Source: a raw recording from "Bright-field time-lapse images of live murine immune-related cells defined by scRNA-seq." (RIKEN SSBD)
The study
The depositors filmed single live mouse cells, then isolated each with an automated cell picker and profiled it by single-cell RNA sequencing, which gave its type. One set covers three cell lines (T cell, leukemia, hematopoietic progenitor); the other covers primary peripheral blood mononuclear cells (CD4+ T, CD8+ T and B cells).

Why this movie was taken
It is one recording of many, made to pair a cell's live appearance with its sequencing-defined type; it was not chosen for any event. It shows one primary CD4+ T cell. Greyscale bright field, one focal plane, Nikon Ti2-E inverted microscope, 20x objective. There is no marker: brightness is optical contrast and depends on focus. 30 frames, 1 min apart, 0 to 29 min; field 32 x 32 µm, enlarged 4x (bicubic) to 0.08 µm per pixel, so the enlargement adds no real detail. Contrast is fixed; no frames were dropped or averaged. The crop appears to be re-centred on the cell in each frame (inferred), so travel across the dish cannot be read. No treatment, stimulus or control is recorded; medium, temperature and substrate are unknown.

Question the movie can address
What do the cell's outline, size and internal texture look like over 29 min, and do they change?

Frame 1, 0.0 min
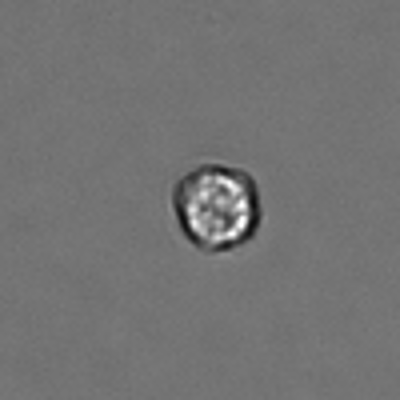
A resting CD4+ T cell is a small lymphocyte whose nucleus fills most of its volume, leaving a thin shell of cytoplasm for its mitochondria and few other organelles. Beneath the plasma membrane, cortical actin tied to the membrane by ERM proteins, with myosin II tension, keeps a circulating cell rounded and covered in short microvilli. In other work, chemokine or antigen-receptor signals loosen this cortex within minutes, and the cell polarizes into a leading edge and a trailing uropod, or spreads. No stimulus is recorded here, so the movie asks how steady one cell's outline, size and texture are over 29 minutes before its RNA is read.

At the start the cell is compact, about 7 µm across, which fits a small, unactivated lymphocyte, and it shows no uropod or broad lamellipodium. Its cortex is not perfectly round: the outline is gently angular, with a low shoulder on one side where the rim is wider and greyer, probably a pocket of cytoplasm beside an off-centre nucleus or a shallow protrusion. The mottled interior probably mixes condensed chromatin with overlying organelles, though without a marker and at one focal plane these cannot be separated. The intact, sharp boundary gives no sign of lysis or apoptotic blebbing.

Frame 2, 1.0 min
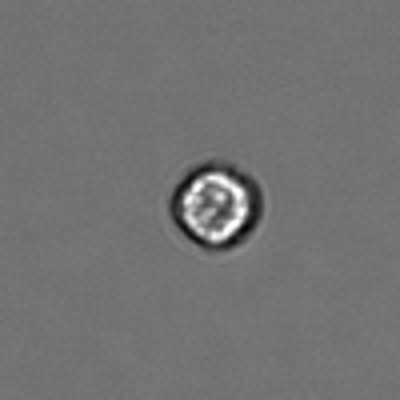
The T cell's surface is not fixed even at rest: within one minute the low shoulder has flattened into the contour, and the widest rim now lies on roughly the opposite side of the cell. Cortical actin turns over in seconds to tens of seconds in other cells, so a shallow protrusion could be withdrawn and another pushed out in this time. Alternatively, a loosely attached cell may have rolled, carrying an off-centre nucleus and its cytoplasmic pocket around with it. One-minute sampling cannot separate these, but a pocket held in a constant position now looks less likely.

The cell stays compact, just over 7 µm across, with no uropod or broad lamellipodium, so there is no sign of sustained polarization or spreading. The interior pattern has also changed, but the thicker dark rim, more continuous bright ring and faint outer halo suggest a focus shift, so neither swelling nor chromatin rearrangement can be inferred.

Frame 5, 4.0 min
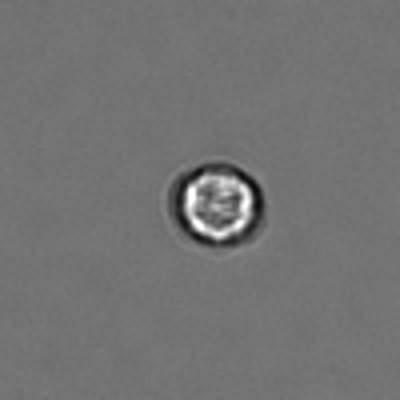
The T cell is making brief protrusions without settling on a front. At 2 min it carries a thin, angular flap reaching about 1 µm beyond the body, on the side where the rim was widest at 1 min. By 3 min that flap is gone and the whole outline is oval, about 8.0 by 6.5 µm, with a low grey crescent at one end and a small shoulder at the other. Both are still there, fainter, at 4 min: the bright interior is nearly round again, but the outline stays slightly oval at about 7.8 by 6.8 µm. The cytoplasm probably shifted from one flap to two low pockets. Loss of the flap as the body lengthens favours real changes in the cortex over rolling of a fixed pocket, although rolling could still move a flap out of view.

The pointed shape suggests a small actin-driven ruffle, probably built by Arp2/3-branched filaments, more than a smooth pressure-driven bleb, but bright field cannot settle it. In other T cells, a sustained front needs persistent Rac signalling and adhesion; neither is measured here, and no uropod forms.

The projected area stays near 40 µm², so there is no lasting spreading. The texture varies partly with focus, so chromatin movement cannot be inferred.

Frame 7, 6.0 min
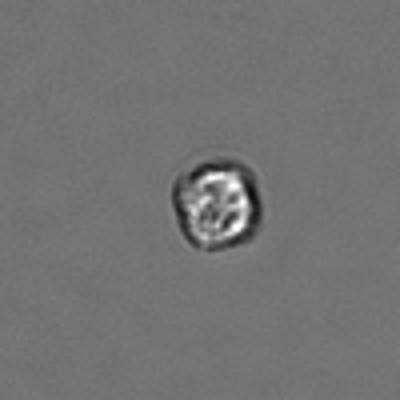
The T cell keeps remodelling its cortex without a stable front, but its sites are not all new: one lasts and another recurs. At 5 min the grey crescent at one end has been drawn in, while a small knob, under 1 µm, projects beside a notch where the low shoulder lay at 3 and 4 min, so that patch has been active for about two minutes. By 6 min the knob is gone, and on roughly the opposite side, close to where the crescent was at 4 min, the cell has a broader, low bulge with a paler interior, while the rest of the outline has become squarish.

The pale bulge is probably organelle-poor cytoplasm pushed out beside the nucleus. Its blunt shape would fit myosin-driven pressure lifting a weak patch of cortex as well as actin-driven ruffling, so the case for ruffles should not extend to every protrusion. Return to nearly the same two sites suggests patches of cortex that stay weak or active for minutes, though slight rocking of the cell could also hide and reveal them.

The body is still about 7 to 7.5 µm across, with no clear spreading or uropod. The coarser dark patches inside could be chromatin or organelles, but the weaker bright ring suggests that focus or cell orientation changed too.

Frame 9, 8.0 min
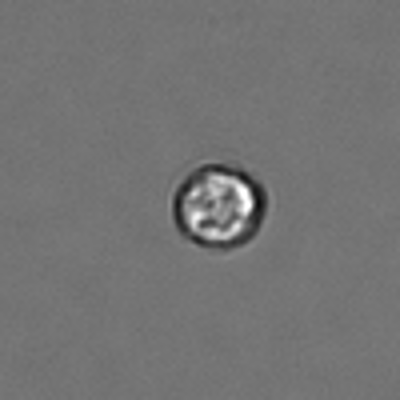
The T cell retracts its pale bulge within a minute and returns to a rounder shape, as expected if the cortex can pull small deformations back in. At 7 min the bulge has gone and the outline is gently polygonal; by 8 min most of the corners have smoothed, leaving a slightly oval body with a low shoulder on roughly the opposite side. In other cells, actin reassembles beneath a bleb and the new cortex draws it back in over about a minute or two, probably through myosin II (PMC4632591), but disassembly of a ruffle could look the same here.

The shoulder appears on the same side at 7 and 8 min. Two frames are too few to call it a front, the low shoulder at 3 to 4 min lasted as long, and it has not grown into a lamellipodium.

The body measures about 7.5 by 6.8 µm, with no clear change in size. The dark interior patches have rearranged again, probably through some mix of organelle movement, cell rotation and focus.

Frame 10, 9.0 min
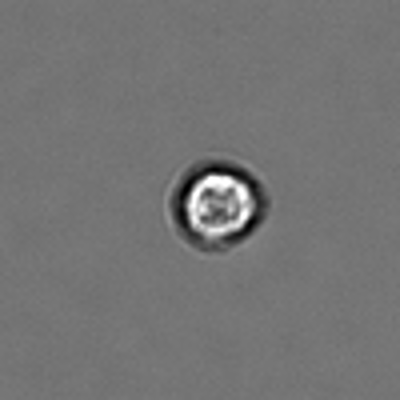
The T cell is still compact and has no polarized front, but its cortex is deforming again at a new site. The dark rim is interrupted by a paler, blunt patch about 1.5 to 2 µm wide, with the contour bulging slightly outside it. This is probably a shallow pocket of cytoplasm pushed out past the nucleus. A pressure-driven bleb or a low actin ruffle would both fit, and a tilt of the cell could also bring such a pocket into view.

The shoulder seen at 7 and 8 min remains on the same side, now as a small, blunt point. Lasting about two minutes, it matches the longest-lived earlier site, but it has not broadened into a lamellipodium, and no uropod opposes it.

The outer edge now spans about 8 by 7.5 µm because it takes in both the point and the bulge, so this is local protrusion and not swelling or spreading of the whole body. The thicker rim, stronger bright ring and wider halo show that focus changed too, so nuclear reorganization cannot be read from the interior.

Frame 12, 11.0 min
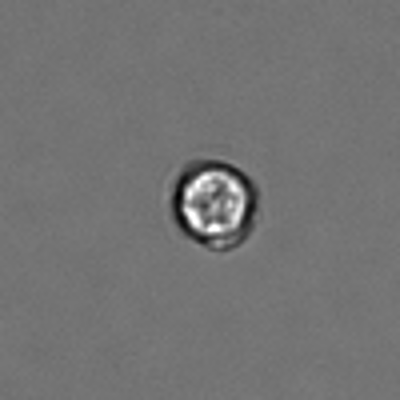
The T cell has retracted one shallow protrusion and, within a minute, formed a clearer one near the same place. At 10 min the pale patch is gone, the rim is continuous again, and the earlier pointed shoulder is only a wider rim on its side. By 11 min a smooth, pale crescent about 3.5 µm wide and 1 µm deep bulges close to the 9 min site, with its own thin edge.

A dark line still separates this crescent from the body. In other cells, a bleb lifts membrane off the old cortex and fills with actin-free cytoplasm (PMC9337749), so a bleb is a good fit here, but a folded ruffle could look similar and the line could simply be the body's optical edge. Return to nearly the same site suggests a locally weak cortex, though rotation could change which pocket is seen.

The body remains about 7 µm across, without a uropod or lasting spreading. The outline had already shrunk to about 7.2 by 6.4 µm at 10 min while the thick rim, bright ring and halo of 9 min persisted, so the larger 9 min span came mainly from the point and bulge that were then drawn in, not from focus. At 11 min the rim is thinner and the internal texture has changed again alongside it, so texture remains uninterpretable.

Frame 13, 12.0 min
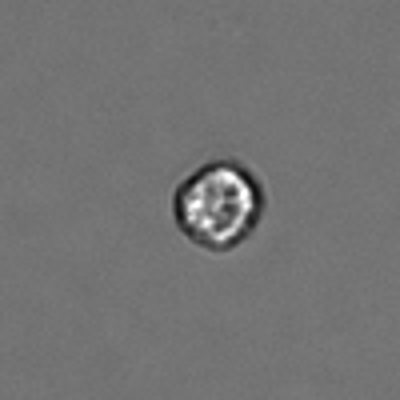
The T cell has lost the separate crescent within a minute, but it may have absorbed the bulge into the body rather than simply pulled it back. The dark line between them is gone. Yet the cell still measures about 7.3 µm along that axis, close to its 11 min span with the crescent included, and the bright interior now reaches farther toward that site. One possibility is that the cortex beneath the bulge came apart, letting cytoplasm or the nucleus move in. Retraction combined with rolling, or a focus change, could give the same view, so this does not settle bleb versus ruffle.

The contour is now a blunt lozenge, with a wider, greyer rim where the crescent was. This fits continuing cortical remodelling without a uropod or broad lamellipodium. The cell is also about 7.2 µm across the other way, within its earlier range, so it shows no clear spreading. Dark patches now gather on one side of the interior and bright spots on the other, perhaps through rotation, but neither can be assigned to chromatin or organelles.

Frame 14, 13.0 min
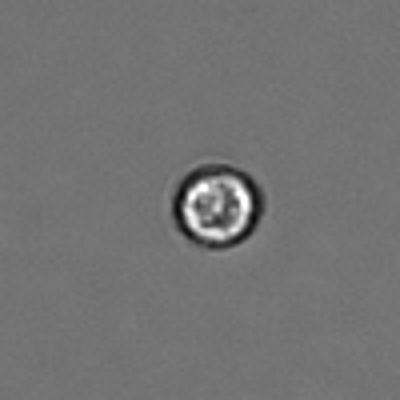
The T cell has pulled itself back to a nearly round shape, so its cortex can still restore an even contour after a run of local deformations. The blunt corners present at 12 min have smoothed out, and the wider, greyer rim at the former crescent site has become as narrow and dark as its neighbours. Actin regrowing under that patch, with myosin tension evening out the surface, is a likely cause, though rolling could also turn an irregular side out of view. If the bulge was absorbed at 12 min, the resulting shape lasted no more than about a minute.

The cell now measures about 7.2 by 6.8 µm, slightly shorter along the bulge axis and with no swelling or spreading. Only a faint, low shoulder remains on one flank, and there is no uropod. The dark patches no longer gather on one side, but the thicker rim and more continuous bright ring indicate a focus change, so this is not evidence of chromatin or organelle movement.

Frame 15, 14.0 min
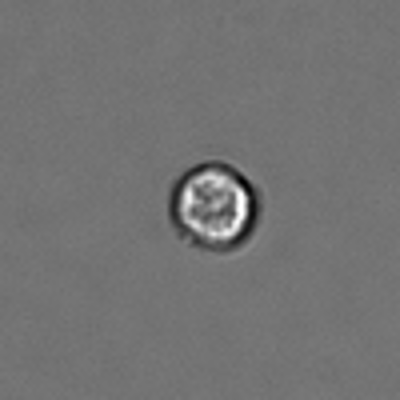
The T cell has broken its nearly round shape within a minute, this time with a ragged deformation instead of a smooth bulge. One side has flattened over about 3 µm, and two small dark points, each well under 1 µm long and about 1 µm apart, project from it with a paler gap between them. Their jagged form fits a small actin-driven ruffle seen edge-on, or a pair of membrane folds, better than a single pressure-driven bleb. Single microvilli, about 0.1 µm wide in other lymphocytes, would be too thin to resolve here, so these would have to be clusters or folds. A crumpled, retracting bleb that rose between frames, or attached material, remains possible.

The faint shoulder on another flank persists from 13 min without growing. The body is about 7.1 by 7.2 µm, with no spreading, uropod or stable front. The internal patches look different again, but the weaker bright ring suggests focus or orientation also changed.

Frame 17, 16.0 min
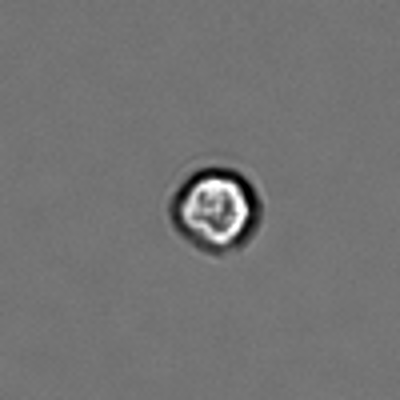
The T cell pushes out a pointed protrusion and withdraws it within about two minutes, again without settling on a front. By 15 min the ragged points have gone, and about a quarter-turn around the cell a pale-centred, tent-like corner reaches roughly 1 µm beyond the body. Pressure alone tends to round a bleb, so the straight edges and sharp tip suggest an actin-supported ruffle like the 2 min flap, or membrane briefly held at an adhesion point, although neither actin nor adhesion is visible here.

By 16 min the corner has collapsed into a bluntly pentagonal outline, with a greyer wedge and small notch at a different site. The bright inner ring is dented on the flank that was ragged at 14 min, perhaps because cytoplasm lies beside an indented nucleus. But the thicker rim and brighter ring indicate a focus shift, so a nuclear shape change cannot be claimed. The cell is about 7.5 by 7.1 µm, with no lasting spreading or uropod.

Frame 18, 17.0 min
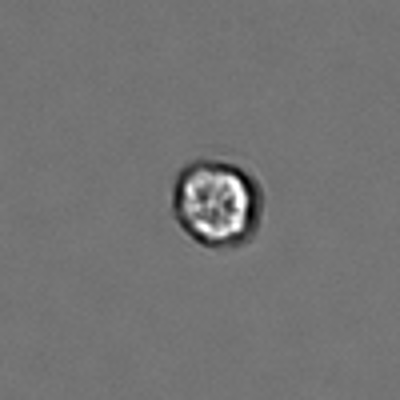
The T cell has evened out one flank and now carries a thin, low shelf along another, so its cortex is still deforming without a settled front. The greyer wedge seen at 16 min has narrowed into a dark rim. Next to it, beyond the former notch, a grey band about 0.5 µm wide follows the contour for roughly 4 to 5 µm. This shelf is longer and lower than the earlier pointed protrusions. It could be a shallow sheet of actin-supported cytoplasm, or the wedge's cytoplasm shifted sideways along the cortex. Slight rolling would carry an off-centre pocket the same way, and one frame cannot tell these apart.

The dent in the bright inner ring has also gone. Its disappearance within a minute fits rotation, a focus change or relaxing cytoplasm, and gives no support for a lasting nuclear indentation. The thinner rim again points to a focus shift. The outline is mildly oval, about 7.8 by 6.7 µm, longest between a blunt corner and one end of the shelf, so the shelf changes the cell's shape without clear net spreading, and there is no uropod.

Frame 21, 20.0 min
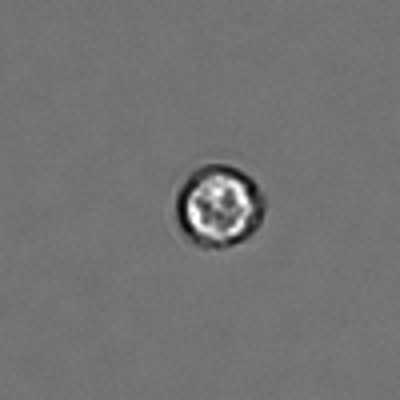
The T cell keeps deforming one flank for about three minutes, longer than most earlier protrusions lasted, but then mostly draws it back in. At 18 min the shelf is less distinct, while beside it a pale blister about 2 µm wide bulges with a thin edge, a good fit to a small bleb. By 19 min a grey crescent about 4 µm long and 1 µm deep fills the shelf flank, and a small shoulder appears almost opposite. At 20 min the outline is nearly round, with only a mottled wedge left on that flank.

Recurrence there suggests a locally weak cortex or lingering actin activity, and argues against fast rolling over these minutes, though not against slight rocking. The opposite shoulder shows that protrusion is still not confined to one front, and no uropod forms.

The body ends at about 7.1 by 6.9 µm, with no net spreading. Its dark patches look coarser, but the thicker rim makes focus a likely contributor.

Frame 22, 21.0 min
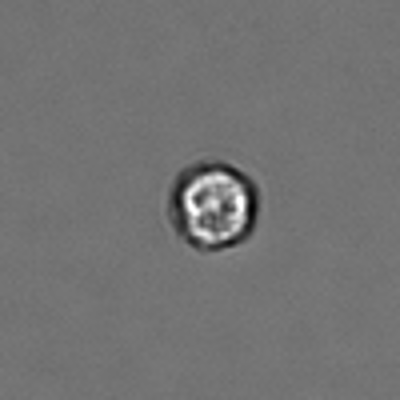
The T cell has drawn in the last of its recurrently active flank and deformed almost directly opposite, so three minutes of activity on one side did not become a stable front. The mottled wedge present at 20 min is replaced by a narrow, even rim. Across the cell, a low grey shelf about 5 µm long and under 1 µm deep now follows the contour and ends in a small notch, roughly on the side where a shoulder appeared at 19 min. Cortical tension pulling in one side while a weak or actin-rich patch yields on the other would fit. A half-turn of the cell could also swap the sides, and the interior pattern is not distinct enough to exclude it.

The bright interior is now slightly longer along the shelf than across it, perhaps because cytoplasm has shifted beside the nucleus, but focus or tilt could do the same. The cell is still about 7.2 by 7.3 µm, with no uropod or net spreading.

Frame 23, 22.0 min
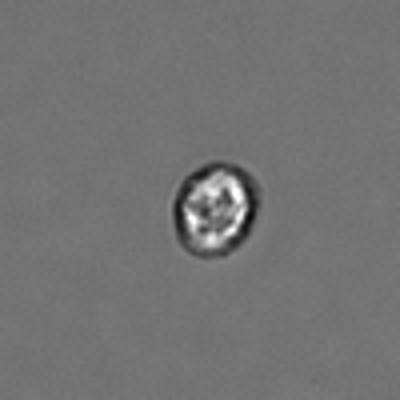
The T cell has shifted from local bumps to a whole-body change, becoming a smooth oval about 7.9 by 6.6 µm. The outline was about as long at 3 min, but the bright interior then stayed much rounder; here the interior is about a third longer than wide, its most elongated shape so far. The low shelf and its notch have gone within a minute, and the cell is now longest roughly along the direction in which the shelf ran. A focus shift alone should not lengthen one axis while narrowing the other, so this is probably a real deformation or a tilted view of a cell that is not spherical.

Cortical tension tightening around the flanks could squeeze cytoplasm toward the ends. In support, the bright interior extends farther into one pole, where the rim is greyer and less sharp, perhaps a broad bulge already merged with the body. The slightly long interior at 21 min may have been an early stage of this. In other work, T cells elongate as they polarize, but here there is no uropod or lamellipodium, and one frame does not show a lasting axis.

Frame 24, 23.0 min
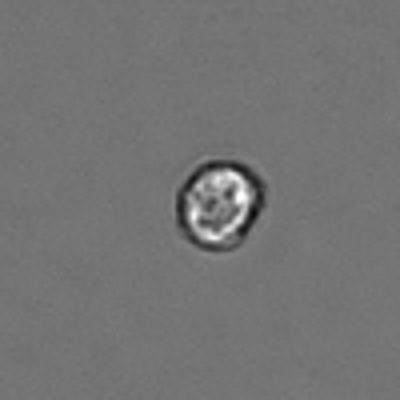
The T cell stays elongated for a second minute along nearly the same axis, so the oval is more than a one-frame view, but it is already relaxing. It now measures about 7.6 by 6.6 µm, its long axis has turned by only about 10 degrees, and the bright interior is still about a quarter longer than wide. The interior has drawn back slightly from the pole it had reached into, which fits cortical tension relaxing around the flanks or pulling the ends back in. A shared axis over two frames is still too brief to call polarization.

Local deformation has resumed as well. One flank is straight and dark-rimmed for about 3 µm, with a blunt corner at one end and a pale pocket about 1.5 to 2 µm wide, with a thin grey edge, at the other. The pocket lies outside the bright ring, so it is probably cytoplasm beside the nucleus, held in a shallow bleb or low ruffle.

Several interior dark patches keep roughly the same arrangement as at 22 min. This argues against a large roll and favours real reshaping, though a slight tilt remains possible. There is no uropod or net spreading.

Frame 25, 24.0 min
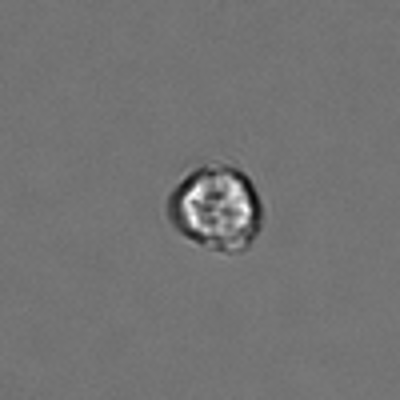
The T cell has kept its shallow pocket for a second minute and turned it into a more complex protrusion, so the weak or active patch of cortex there has not yet been pulled flat. The pale pocket, still about 1.8 µm wide, now bulges more distinctly past the body, and a smaller one about 1 µm wide lies beside it across a dark bridge. A darker line separates both from the bright interior. Neighbouring blebs lifted off a remaining cortex, with membrane still anchored between them, would look like this, but so would a folded ruffle.

The straight flank beside the pocket has rounded out, while about a quarter-turn away on the other side the rim has widened into a grey wedge roughly 1 µm thick, probably more displaced cytoplasm. With two sites deforming at once, there is still no single front or uropod. The outline spans about 7.7 by 6.6 µm, but its long axis now runs toward the wedge, close to a right angle to the oval of 22 and 23 min, so that axis did not last. The interior patches have rearranged since 23 min, so tilt or focus may contribute. There is no net spreading.

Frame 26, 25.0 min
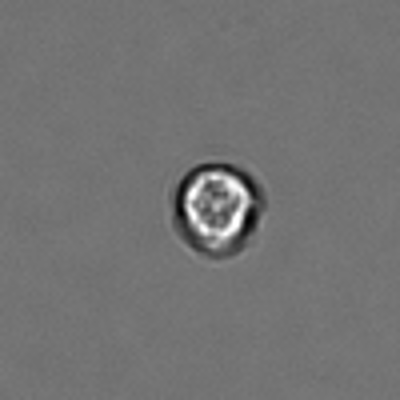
The T cell has replaced its two separate pockets with one broad, shallow cap on the same side, probably as the neighbouring protrusions merged or their cytoplasm spread along the cortex. The pale pockets and the dark bridge between them are gone. A grey band up to about 1 µm thick now follows that end of the cell for roughly 6 µm, and the bright interior tapers toward it, with a small pale spot in between. If these were blebs, loss of the anchored membrane between them would join them, but a ruffle folding flat or a tilt of the cell could look the same.

The grey wedge has left its earlier flank, perhaps joining one end of the cap. Between a quarter- and a third-turn from the middle of the cap, a new low knob projects about 0.7 µm beside a gap in the dark rim. Activity has thus lasted about two minutes on one side, still without a single front or uropod.

The cell spans about 7.7 by 7.0 µm with the cap included, so the body itself has not clearly spread. The thicker rim and stronger bright ring indicate a focus shift, so the finer internal mottling does not show chromatin change.

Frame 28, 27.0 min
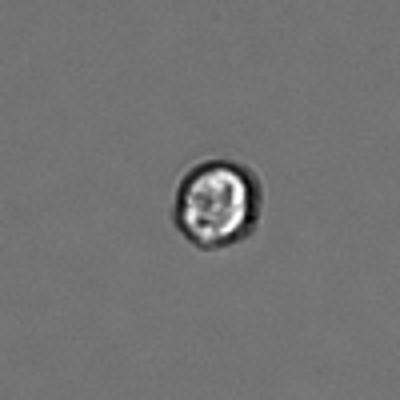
The T cell held its broad cap for another minute, then drew it in or absorbed it, so even this longer-lived activity did not become a stable front. At 26 min the cap is still there, thinly rimmed over a mottled, paler band that may be cytoplasm with some organelles. The former knob is gone, and a faint new one, under 1 µm high, lies nearly opposite the cap and about a fifth of a turn from the old one. Because the cap stayed put while the knobs changed, in-plane rotation cannot explain that step.

By 27 min the bright interior reaches a blunt corner where the cap was, much as at 12 min, which would fit cytoplasm or nucleus filling the bulge. A grey crescent about 5 to 6 µm long and up to 1 µm deep now lies on an adjacent flank, through new protrusion, sideways flow of cytoplasm, or rolling. The cell spans about 7.5 by 6.6 µm, without spreading or a uropod. Its dark patches have rearranged, probably partly through tilt or focus.

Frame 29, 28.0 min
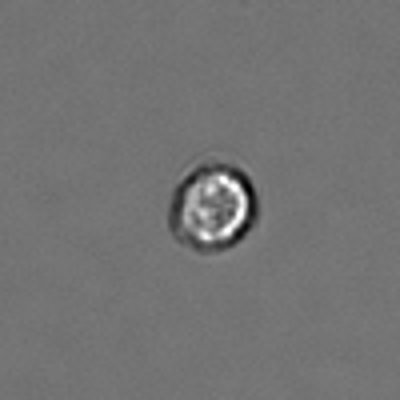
The T cell has drawn in its grey crescent within a minute and now deforms nearly opposite, much as it switched sides between 20 and 21 min. The former crescent flank has a narrow, even, dark rim. Across the cell, a grey band about 4 to 5 µm long and roughly 1 µm deep follows the contour and ends in a small notch, and the bright ring beside it has dulled. This is probably cytoplasm displaced beside the nucleus, in a shallow bleb or low ruffle. A faint shoulder was already there at 27 min, which favours local growth over a half-turn of the cell, though rolling remains possible.

The blunt corner left by the earlier cap has rounded out, as cortical tension would do. The cell spans about 7.6 by 6.6 µm, slightly oval but with almost the same projected area as at 27 min, so cytoplasm is being redistributed without net spreading, and no uropod forms. Its coarse dark patches have given way to finer mottling, which tilt or focus could explain.

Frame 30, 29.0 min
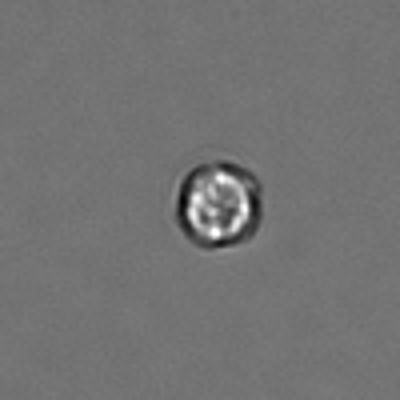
The T cell ends the recording still remodelling its cortex without a stable front: it has drawn in the 28 min band and its notch within a minute and now deforms on the far side. The former band's flank has a narrow, dark rim. Roughly opposite, a thin-edged pale pocket about 1 µm wide sits outside the bright ring, with a separate grey wedge about 2 to 3 µm long farther along that flank. Both are probably displaced cytoplasm, in a small bleb or fold of membrane. A few bright interior spots keep roughly their places, which makes a half-turn less likely than retraction and fresh protrusion, though tilt remains possible.

The cell spans about 7.0 by 7.1 µm, essentially its starting size, and no uropod or lasting lamellipodium formed in 29 minutes. That fits a live, unpolarized lymphocyte whose cortex yields locally and recovers within minutes. Its texture varied with focus and orientation, so chromatin change remains untested.

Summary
A circulating CD4+ T cell has a large nucleus inside a thin shell of cytoplasm, enclosed by a membrane-tethered actin cortex. In other work, myosin II tension keeps such cells round, while local weakening allows blebs and branched actin builds ruffles. Neither molecule is visible here.

This cell stayed compact but kept changing its outline. A pointed flap rose by 2 min and had gone by 3 min, when the whole outline was briefly oval with low pockets at both ends. A pale bulge at 6 min was withdrawn by 7 min, and a smooth crescent at 11 min lost its separate edge by 12 min, with the cell nearly round again at 13 min. Some activity lasted two to three minutes on one side: 3 to 5, 7 to 9, 17 to 19 and 23 to 26 min. At 22 and 23 min the cell was oval along one axis, which was lost by 24 min. From 27 to 29 min, deformation changed sides twice. The cortex probably yielded locally and recovered within minutes, without establishing a lasting front or uropod.

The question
Partly answered. The outline clearly changes: compare the angular cell at 0 min, the blunt pentagon at 16 min, the flat flank and pale pocket at 23 min, and the pocket and wedge at 29 min. Projected size shows no net change, about 7 µm across and 38 µm² at both ends. It rises and falls by a few µm² as pockets come and go; the 8 µm span at 9 min included a point and a bulge and was gone at 10 min under similar focus. The cell never exceeded about 1.2 times as long as wide, whereas two other CD4+ T cells of the dataset reach nearly twice. A single plane cannot give volume.

Internal texture looks different in almost every frame, but focus and orientation vary too (9 and 16 min against 0 and 23 min), so real movement of chromatin or organelles remains unresolved.

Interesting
1. Deformation jumped to roughly the opposite side at 20–21, 27–28 and 28–29 min. Sites may compete through shared cortical tension or pressure. Confidence is low to moderate, because rolling could mimic it (though interior spots kept their places at 28–29 min) and three switches could be chance. Test with actin and myosin reporters in many cells, a surface mark to track rotation, and imaging every few seconds.

2. Some bulges seemed to be absorbed into the body (11–12 and 26–27 min), with the bright interior reaching their site. The old cortex beneath may dissolve, letting cytoplasm or nucleus move in. Confidence is low. Test with membrane, actin and DNA labels in fast z-stacks; blebbistatin and CK-666 would help separate blebs from ruffles.

3. The 22 min elongation (7.9 by 6.6 µm) eased only partly by 23 min (7.6 by 6.6 µm), on nearly the same axis and with matching interior patches, then gave way at 24 min to a long axis almost at right angles. The 3 min oval was as long but its interior was rounder. It could be a failed attempt at polarizing, or tilt. Confidence is moderate for deformation and low for polarization. Test whether chemokine prolongs such episodes, using a Rac sensor and a uropod marker.

